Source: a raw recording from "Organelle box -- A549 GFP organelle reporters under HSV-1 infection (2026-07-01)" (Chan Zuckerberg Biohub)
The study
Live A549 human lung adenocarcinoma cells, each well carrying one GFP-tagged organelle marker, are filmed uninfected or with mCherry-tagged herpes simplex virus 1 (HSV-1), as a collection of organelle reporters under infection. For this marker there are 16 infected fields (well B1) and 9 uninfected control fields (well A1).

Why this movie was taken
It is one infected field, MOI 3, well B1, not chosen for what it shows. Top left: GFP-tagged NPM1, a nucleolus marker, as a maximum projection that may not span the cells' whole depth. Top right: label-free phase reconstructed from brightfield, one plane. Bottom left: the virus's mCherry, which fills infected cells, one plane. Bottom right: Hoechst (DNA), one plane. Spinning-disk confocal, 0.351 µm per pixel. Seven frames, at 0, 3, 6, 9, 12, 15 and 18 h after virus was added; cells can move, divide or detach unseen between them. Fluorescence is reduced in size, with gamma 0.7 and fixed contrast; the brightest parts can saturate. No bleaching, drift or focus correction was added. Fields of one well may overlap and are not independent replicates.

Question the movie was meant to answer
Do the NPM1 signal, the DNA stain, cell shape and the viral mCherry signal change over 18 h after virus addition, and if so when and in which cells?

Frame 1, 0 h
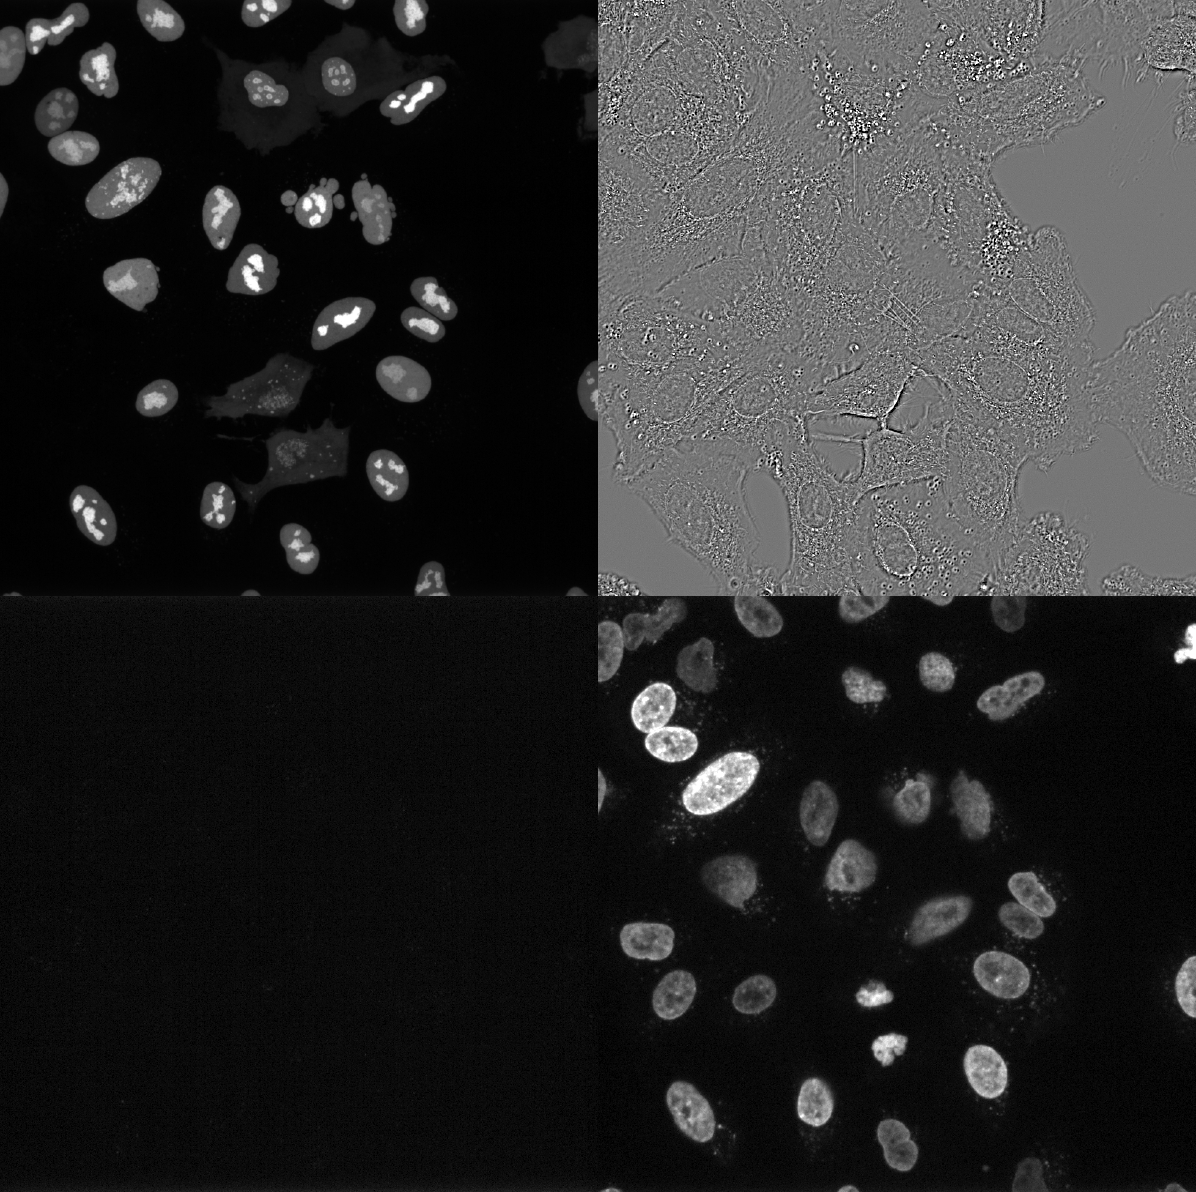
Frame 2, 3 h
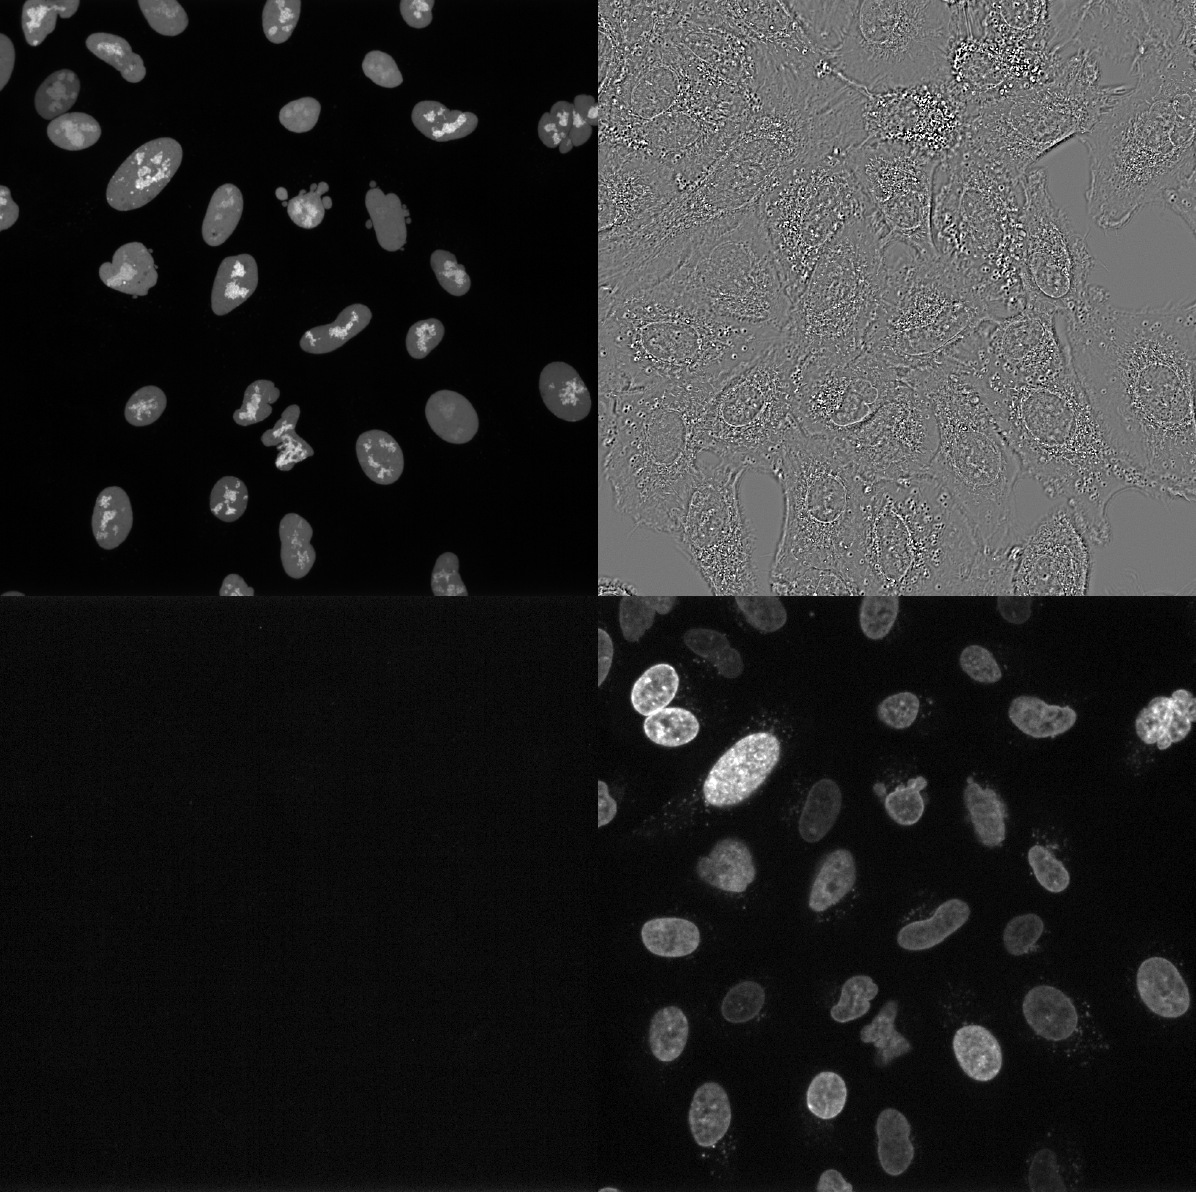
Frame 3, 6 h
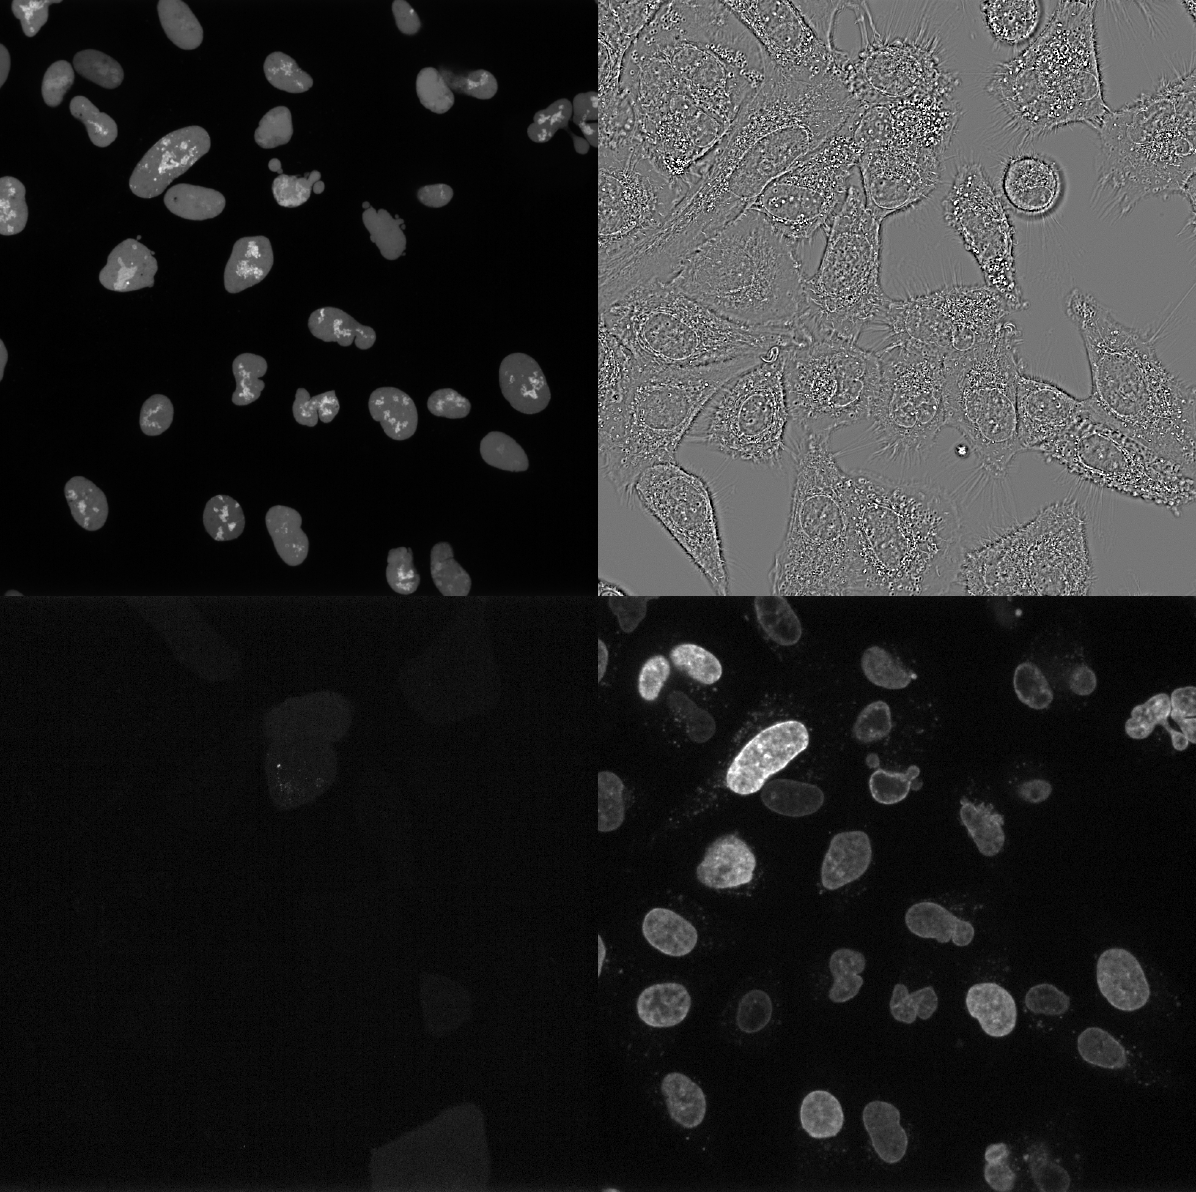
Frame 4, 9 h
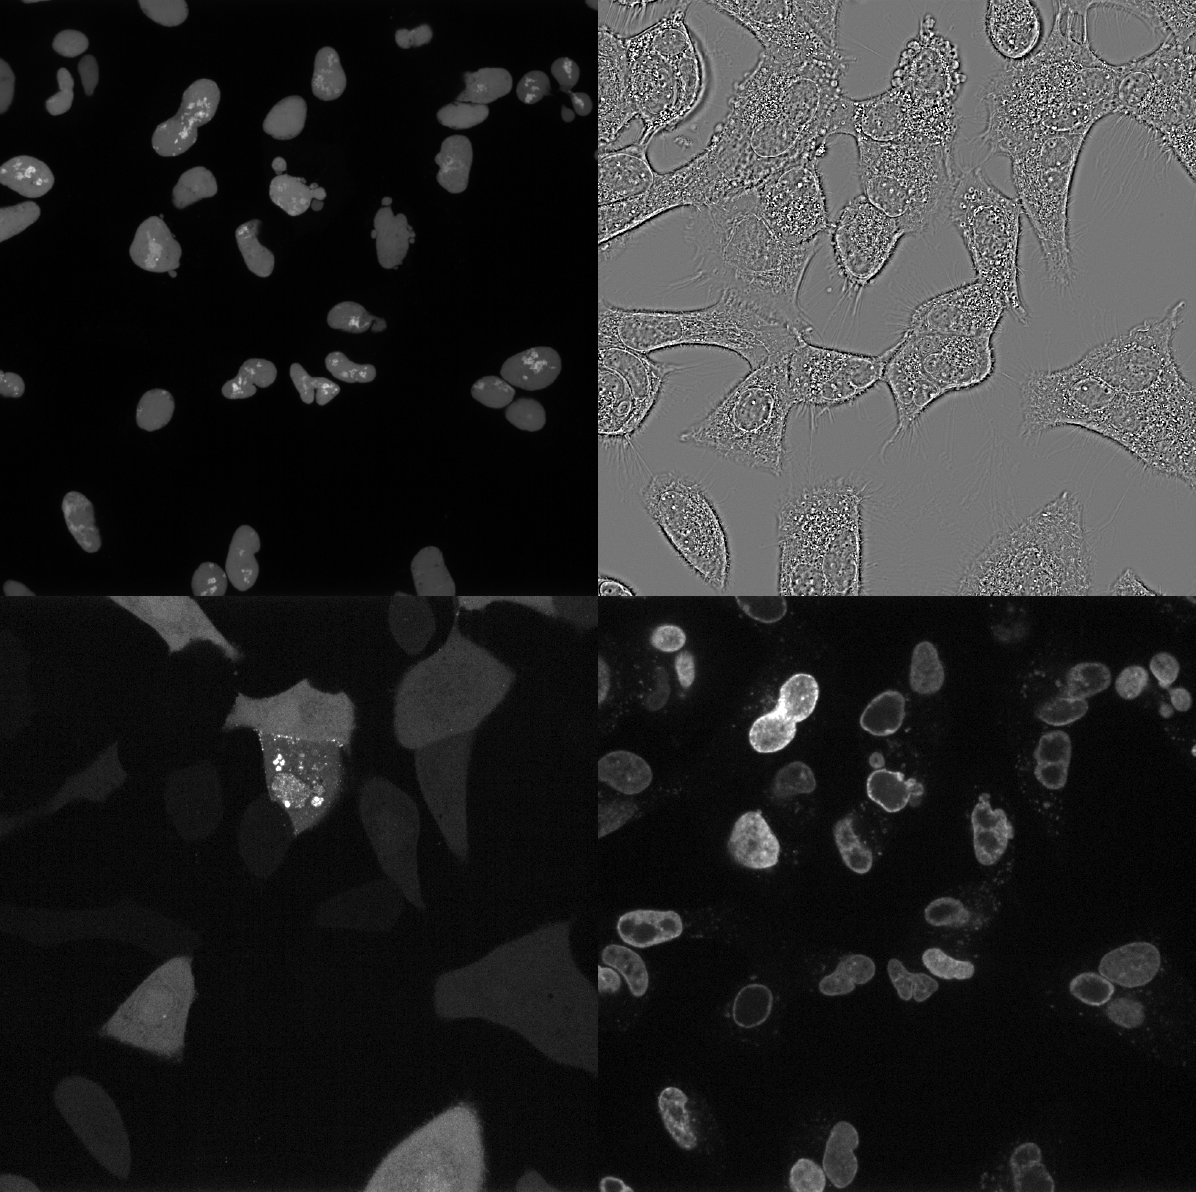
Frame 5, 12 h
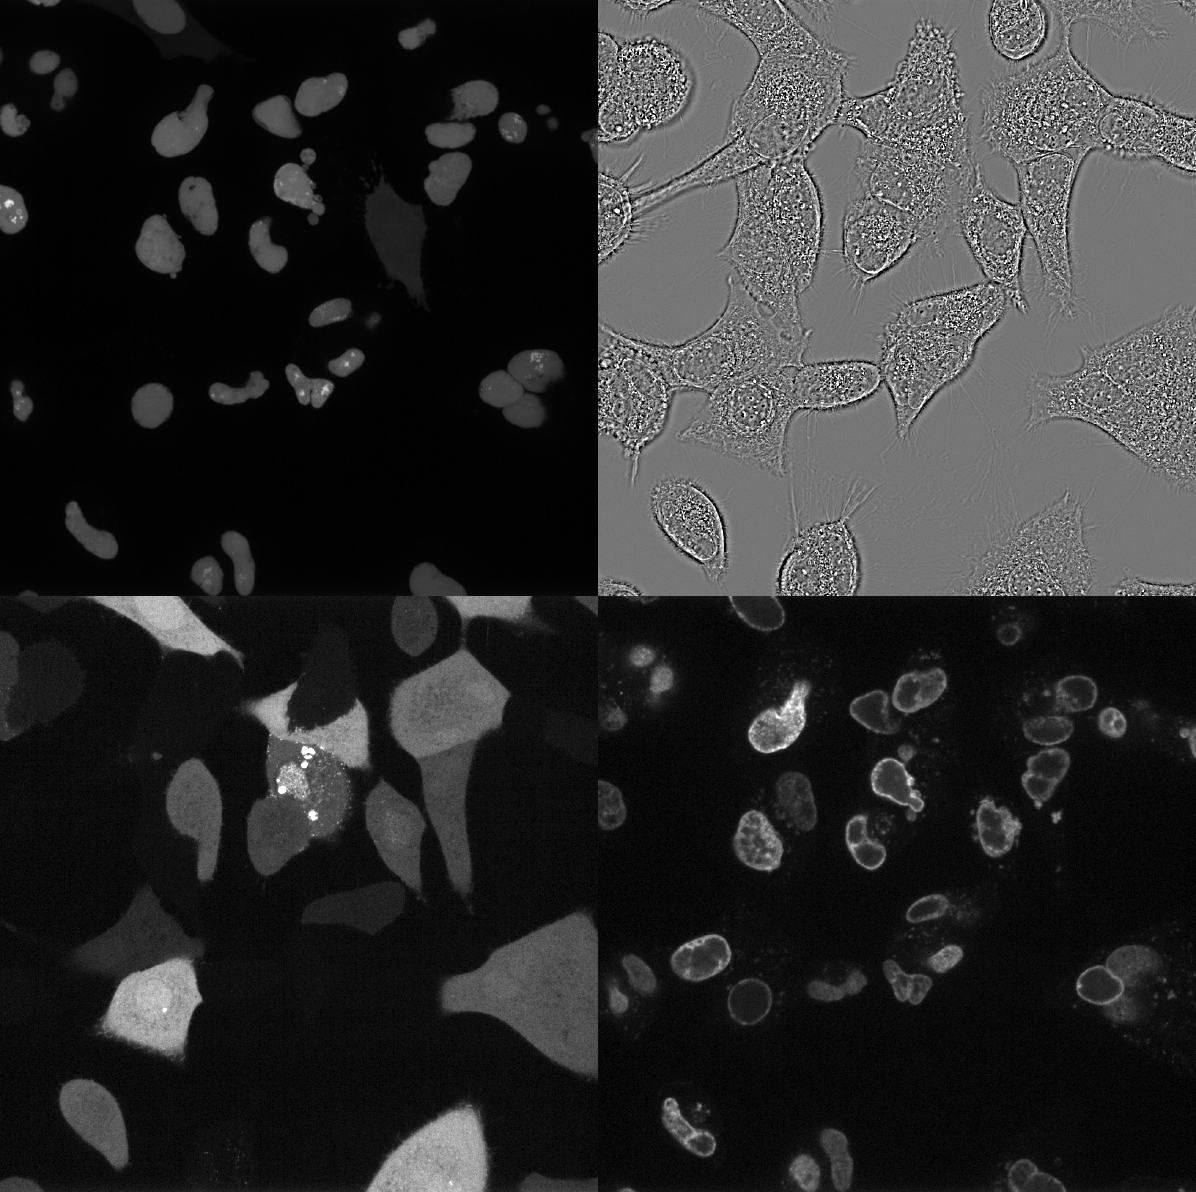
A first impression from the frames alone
Nucleoli lose NPM1 before the viral reporter is detectable. By 3 h smooth NPM1 masses have become dim, ragged clusters and a few nuclei are almost even, while mCherry is at background everywhere. Three uninfected fields keep bright, smooth nucleoli, and two other infected fields repeat the early loss. Several cells disperse NPM1 or rearrange DNA hours before mCherry shows. In other work UL24 is sufficient to redistribute NPM1, but such early action is not established here. A tegument or immediate-early effect, reduced rRNA synthesis, slow reporter maturation or an inoculum component are all possible (inference). NPM1 may be an earlier infection readout than the reporter.

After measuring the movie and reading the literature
Nucleoli lose NPM1 before herpes reporter shows
In 20 of 21 cells followed in four fields of one herpes-infected well, the nucleolar protein NPM1 had faded from the nucleoli before the virus's red reporter became visible, typically by about 3 hours, but what causes this was not tested.

NPM1 normally packs the granular part of the nucleolus. HSV-1 is known to scatter it across the nucleus; the question is when.

First, what was not tested. There is no mock-lysate or inactivated-virus well, no viral-protein stain and one well per condition. The cause is therefore inferred.

The reader's main observation holds. In the main field, bright smooth nucleoli at 0 h are dimmer and fragmented at 3 h and mostly gone by 12 h. The nucleolus/nucleoplasm ratio falls from 3.60 to 2.67 at 3 h and 1.15 at 18 h; three further infected fields follow the same course. Two uninfected fields keep smooth nucleoli for 18 h. In nuclei followed individually, 48/57 infected lost more than 15% by 3 h, against 5/22 controls, all five in field A4. Median ratios fell to 0.69 and 0.91 of their start, so part of the drop is shared, probably bleaching or settling (inference).

No infected nucleus exceeds background mCherry at 3 h (0/90), yet 24/90 already have nearly even NPM1, against 0/43 controls. In 21 cells followed long enough, NPM1 loss came first in 20 and in the same frame in one; with a stricter cut-off it came first in 15–17 and tied in 4. All 67 nuclei still segmented at 18 h are mCherry-positive, so early mCherry-negative cells are probably infected cells not yet reporting.

Several results qualify this. The wells already differ at 0 h (p=0.027). Unpaired 3 h tests fail in two fields. Evenness at 3 h favours nuclei that began pale in three of four fields. Measured raggedness is small at 3 h. Early loss relates weakly to when mCherry appears (rho 0.45) and not to its 9 h level. Earlier DNA rearrangement was not established.

Projection matters: nucleoli dim while the nucleoplasm stays level, but a maximum projection cannot show mass balance. The mCherry is one plane with a black point, so dim reporter may be missed, lengthening the lead. Its promoter and maturation are unrecorded; a published ICP0 reporter is visible at 2–3 h. Preceding mCherry does not mean preceding viral gene expression.

In print, NPM1/B23 dispersal and UL24's role are established, UL24 is late, and fixed HeLa work found B23.1 not markedly affected until after 8–14 h. What is left as new is partial loss by 3 h and its within-cell order in live A549 cells. Calle 2008 could not be opened, so this is provisional.

Deciding test: dense 0–4 h imaging with inactivated virus, mock lysate, a protein-synthesis block and ICP4 staining.

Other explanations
1. Inoculum, medium or handling effect common to the well, independent of viral gene expression, about 18%. For: at 3 h the whole population shifts together. Against: it progresses rather than recovering, and nearly all cells are infected in the end. Not excluded; no inoculum control.
2. Bleaching or imaging drift as the main cause, about 7%. For: controls fall 9% and A4 more. Against: infected fall 31%, nucleoplasm is level, nucleoli fragment.
3. Projection or focus, about 5%. GFP is a maximum projection that may miss depth: nucleolar planes outside the stack would lower the ratio, and it can hide a nucleoplasmic rise. Against: four infected fields alike, controls not, nuclei sharp at 3 h. mCherry is a single plane, with a black point and 8-bit display, so dim reporter can be missed; that would lengthen the apparent lead.
4. Saturation: clips 0 h nucleoli in about 2% of core pixels, so loss is if anything underestimated.
5. Cell-state mix: pale nucleoli exist in controls; it explains which nuclei look even first, not the paired within-cell drop.
Mechanisms (tegument, immediate-early protein, less rRNA synthesis, host shut-off) cannot be separated here.

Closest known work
Nearest opened: PMC2885023 (Stow et al. 2009): fixed HeLa, MOI 5, antibody to B23.1 (NPM1). Same: NPM1 leaves nucleoli in HSV-1 infection. Differs: at 7 h B23.1 still marks nucleoli, and they say it is 'not markedly affected until after 8–14 h'. Left as new: partial loss by 3 h and its within-cell order against a reporter, in live A549 with GFP-NPM1. The two need not conflict: most nuclei here also keep recognisable nucleolar NPM1 at 3 h. The Fig. 1b caption suggests the comparison; the figure was not seen.
PMC3019417 (Pearson et al. 2011 abstract; opened): UL24 involved in and sufficient for B23 redistribution; no live timing.
PMC10535440 (opened): UL24 late; looks at 9 and 18 h; nucleolin.
PMC9412354 (opened): reviews NPM1 dispersal in HSV-1 as dependent on late UL24; its own data are KSHV.
PMC7948757 (opened): live HSV-1 timestamp virus, ICP0 at 2–3 h, gC-mCherry later; returned passages do not treat nucleoli.
PMC5722503 (opened): Pol I inhibition lowers HSV-1 ICP0 transcripts; a different question.
PMC6832731 (opened): replication compartments exclude the nucleolus.
PMC2346767 (Calle 2008): not in the open collection. Lymberopoulos 2011 on B23: not read.

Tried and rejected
Bleaching as sole cause (controls fall 9%, infected 31%). Focus as sole cause (four infected fields alike). Perimeter-based raggedness: overlaps controls; thickness shows only a small change at 3 h. Unpaired field tests at 3 h: B13 p=0.019, B8 0.007, B0 0.26, B4 0.33; pale and bright nuclei mix, so paired tracking was used. Early loss against 9 h mCherry level: null (rho -0.26); against starting ratio: rho 0.28, p=0.22. Tracks use nearest-match linking across 3 h gaps, with lost or filtered nuclei not counted: 57 infected nuclei paired, 21 followed to 9 h or more. The <75% cut-off in a check is close to control A4's median (0.78), so it is not specific; the <60% and <50% cuts carry the claim.

